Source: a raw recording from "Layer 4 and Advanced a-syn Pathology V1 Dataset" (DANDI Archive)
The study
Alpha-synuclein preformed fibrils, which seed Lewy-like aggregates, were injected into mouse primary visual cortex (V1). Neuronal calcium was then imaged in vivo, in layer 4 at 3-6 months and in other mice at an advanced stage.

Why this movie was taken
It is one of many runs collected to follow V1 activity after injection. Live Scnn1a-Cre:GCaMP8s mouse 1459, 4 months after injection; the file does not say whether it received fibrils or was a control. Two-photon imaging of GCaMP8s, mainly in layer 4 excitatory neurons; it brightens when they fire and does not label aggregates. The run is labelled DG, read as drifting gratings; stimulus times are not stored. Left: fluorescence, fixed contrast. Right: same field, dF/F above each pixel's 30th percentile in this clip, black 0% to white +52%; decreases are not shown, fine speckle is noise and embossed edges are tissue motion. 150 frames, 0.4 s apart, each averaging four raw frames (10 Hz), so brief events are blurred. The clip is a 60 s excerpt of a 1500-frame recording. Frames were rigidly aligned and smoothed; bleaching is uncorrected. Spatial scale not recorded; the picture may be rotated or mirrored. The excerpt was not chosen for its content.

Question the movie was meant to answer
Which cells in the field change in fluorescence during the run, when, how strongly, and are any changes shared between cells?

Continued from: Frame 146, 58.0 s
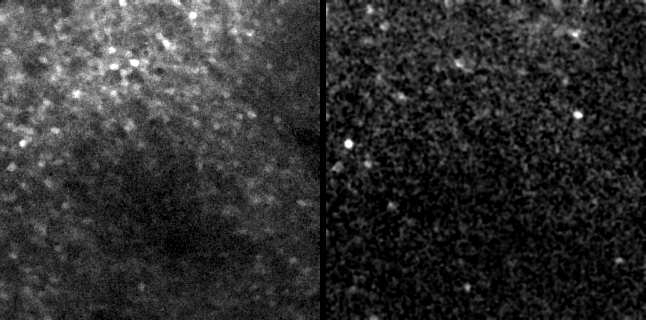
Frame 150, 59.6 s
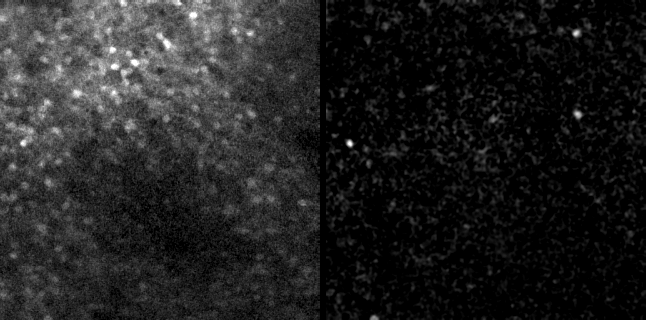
The population slips into another lull, with high calcium now confined to a few well-separated neurons. Two somata already strong at 58.0 s, on opposite flanks of the dense zone, stay high through 59.6 s despite a modest decline, so each has probably fired repeatedly or continuously. A third, beyond the dense zone's upper flank, strengthens from 58.0 s, holds through 59.2 s and then dims, consistent with a short bout. A sparse-region soma cut by the field's edge also stays raised.

The weaker recruits do not last. Several sparse-region cells fade over 0.4 to 1.2 s, as calcium clearance would produce. One dense-zone rise flickers as a crescent and is gone by 59.6 s, so motion may account for it.

The diffuse signal peaks again at 58.8 s, 4 s after the peak at 54.8 s, then collapses by 59.6 s. Somata are briefly softer at 59.2 s, when the tissue jitters, but are as sharp at 59.6 s as at the peak, so fading neuropil activity explains the overall fall better than a focus shift. The clip thus ends with sparse, staggered somatic activity that outlasts the field-wide swings.

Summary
Layer 4 excitatory neurons turn thalamic and recurrent input into spikes, and each spike admits calcium that GCaMP8s reports before it is cleared. Over this minute, small, changing sets of cells fired against a mostly quiet population. Two dense-zone somata stayed at the top of the dF/F scale until about 6 to 7 s, then wound down as others took brief turns. A deep lull at 13.2 s came before a clustered burst at 18.4 to 18.8 s, which broke up within 0.4 s. At 24.4 s one flank neuron switched on and then dominated the clip: it was raised until about 35.6 s, restarted at 37.2, 44.8 and 56.8 s, and was still high at the end. A neighbour carried the signal while it faded near 56 s. A strip of sparse tissue brightened at 29.6 s and again at 34.0 s. The broadest event since the opening seconds came at 42.0 to 43.2 s. The field-wide signal rose and fell by several percent, with a clear rhythm of about 4 s.

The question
The movie answers this largely. A small minority of somata brightens, some by more than 52%: two at 0 to 6 s, a dense-zone cell at 18.4 s, the flank cell from 24.4 s, several at 42 to 43 s, a border cell at 48.4 s, and others to the end. Bouts last from under 1 s to about 11 s. Peaks above the scale are not shown. Changes are shared in two ways. The whole field swings together, with lows at 13.2, 32.8 and 36.8 s and peaks spaced about 4 s apart, and many somatic onsets fall on the rising part of that cycle, notably at 18.4, 42.4, 48.4 and 58.0 s. Offsets differ between cells. Because stimulus times are not stored, grating responses are inferred, tuning cannot be measured, and pathology effects cannot be judged.

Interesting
1. The field-wide signal repeats about every 4 s. Another run from this mouse and runs from two other mice show the same period clearly, and two further runs only weakly. A grating cycle is the likeliest cause; one published mouse V1 protocol used 2 s blank and 2 s grating [PMC10060165], and layer 2/3 neuropil responds reliably to gratings [PMC5519560]. The swing scales with local brightness, which argues against stray screen light, and does not follow residual motion. I am fairly sure of the rhythm, less of its cause. Test with stimulus logs.

2. One flank neuron was raised for most of the last 35 s, including field-wide lows at 37.2 and 44.8 s. Sustained or repeated spiking is likely. Cells with long elevations also appear in other mice, treatment unknown, so this is not by itself a sign of pathology. In another cortical area, fibril-seeded mice showed stronger sensory responses [PMC8643497]; here that is only speculation. Test with 10 Hz traces, targeted recording, and phospho-synuclein staining matched to imaged cells in treated and control mice.

3. A strip of neighbouring somata and neuropil in sparse tissue rose at 29.6 s and again at 34.0 s, each time more than the dense zone. Shared retinotopic input is possible. My confidence is moderate, since the event recurs in place. Map retinotopy and compare with a z-stack.

